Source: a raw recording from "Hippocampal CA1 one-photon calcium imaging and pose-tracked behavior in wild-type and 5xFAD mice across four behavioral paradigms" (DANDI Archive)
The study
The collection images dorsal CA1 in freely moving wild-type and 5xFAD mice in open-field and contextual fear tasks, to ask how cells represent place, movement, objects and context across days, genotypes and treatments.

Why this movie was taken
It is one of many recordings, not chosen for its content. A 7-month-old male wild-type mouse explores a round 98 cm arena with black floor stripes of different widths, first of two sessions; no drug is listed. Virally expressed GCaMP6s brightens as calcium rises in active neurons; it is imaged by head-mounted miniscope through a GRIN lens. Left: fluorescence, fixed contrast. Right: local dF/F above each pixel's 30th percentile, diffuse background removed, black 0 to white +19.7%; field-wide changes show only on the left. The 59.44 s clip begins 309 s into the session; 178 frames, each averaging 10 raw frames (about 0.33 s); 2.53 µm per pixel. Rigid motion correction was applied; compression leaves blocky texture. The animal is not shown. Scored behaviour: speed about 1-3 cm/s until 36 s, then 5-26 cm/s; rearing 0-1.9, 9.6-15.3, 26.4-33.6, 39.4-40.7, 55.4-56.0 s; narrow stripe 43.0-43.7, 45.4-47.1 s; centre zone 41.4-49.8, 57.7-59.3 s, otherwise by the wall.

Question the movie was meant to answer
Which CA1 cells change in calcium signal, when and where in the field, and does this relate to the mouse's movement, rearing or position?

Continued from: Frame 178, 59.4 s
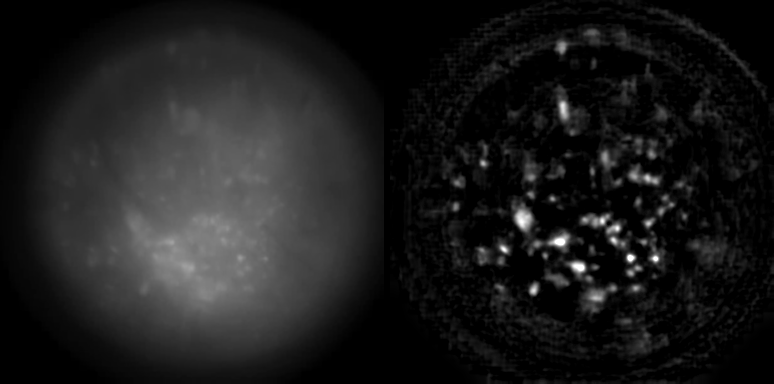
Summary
CA1 pyramidal cells integrate CA3 and entorhinal input under strong local inhibition. GCaMP6s reports their bursts as calcium rises that fade over a second or more, though the CAG promoter may also label interneurons and astrocytes. At first a few somata were active and a diffuse lower patch decayed (0-2.7 s). Activity then passed in steps between neighbouring patches, a chain and then an arc (3-10.4 s), broke into separate schedules, and moved to a right-hand column (19.5-25.9 s) that tapered by 33.6 s. From about 34 s, before running, broader recruitment began and the whole field brightened, by about 30% at 39 s. During running, an upper-flank cell and then a central pair fired (38.6-44.7 s).

The largest event ignited at about 45.7 s, spread one way at roughly 35-40 µm/s, stalled near 50.0 s and recovered broadly in the order of recruitment, each place staying high for about 4 s: probably a local calcium wave. A second cluster lit at 52.4 s, followed by a chain towards the right-central cells (57.1-58.8 s) and single-cell onsets at 59.1 s. Many somata stayed sharp, but the faint stretched sources seen after running began may include residual tissue motion.

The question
The movie answers this partly. It shows clearly when and where CA1 signals change: the right-hand column at 22.2-25.9 s, the large left-central territory at 45.7-52.1 s, and dispersed somata by 59.4 s. Field-wide fluorescence follows the change from slow to fast movement, but it began rising before the run, and with only one such transition its cause (neuropil, glia, blood flow or optics) is open. No cell-level behavioural link is established. Column recruitment preceded the 26.4 s rear, and the large event overlapped the second narrow-stripe crossing but not the first, then outlasted it. Right-central cells came on after centre entry (43.0-44.7 s), yet some persisted after exit at 49.8 s. One upper central cell lit about 4 s into both long rears, but also between them. Place tuning needs repeated visits.

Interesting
1. The territory active from 45.7 s spread slowly and recovered within seconds. Minute-long clips from the same mouse a week later and from two other wild-type mice showed no event of this size. It is faster than the indicator-linked CA1 micro-waves reported with synapsin vectors (5-25 µm/s) [PMC11265795], yet small and one-sided for spreading depolarisation; an astrocytic part is possible. I am confident of the spread, not of the cause. Test: record local field and DC potentials, and compare lower viral titres, transgenic or neuron-only expression.

2. Active cells surrounded a quiet core at 10.4 s and a different one, about 80 µm away, at 25.9 s. Neither was permanently silent: the bright column later ran through the first, and the second was lit at 4-5 s and again at about 34 s. Local inhibition or recovery after firing could hold a core silent, or background subtraction could darken it. My confidence in either is low. Test: extract raw traces without local subtraction, then image interneurons with two-photon microscopy.

3. Some somata stayed bright for many seconds while the mouse moved slowly, such as the left-central cell (about 30-37 s). This suggests repeated firing, or slow calcium clearance in unhealthy or overexpressing cells. I am confident of the duration, not the cause. Test: combine spike recording with imaging, and check for nuclear indicator filling.

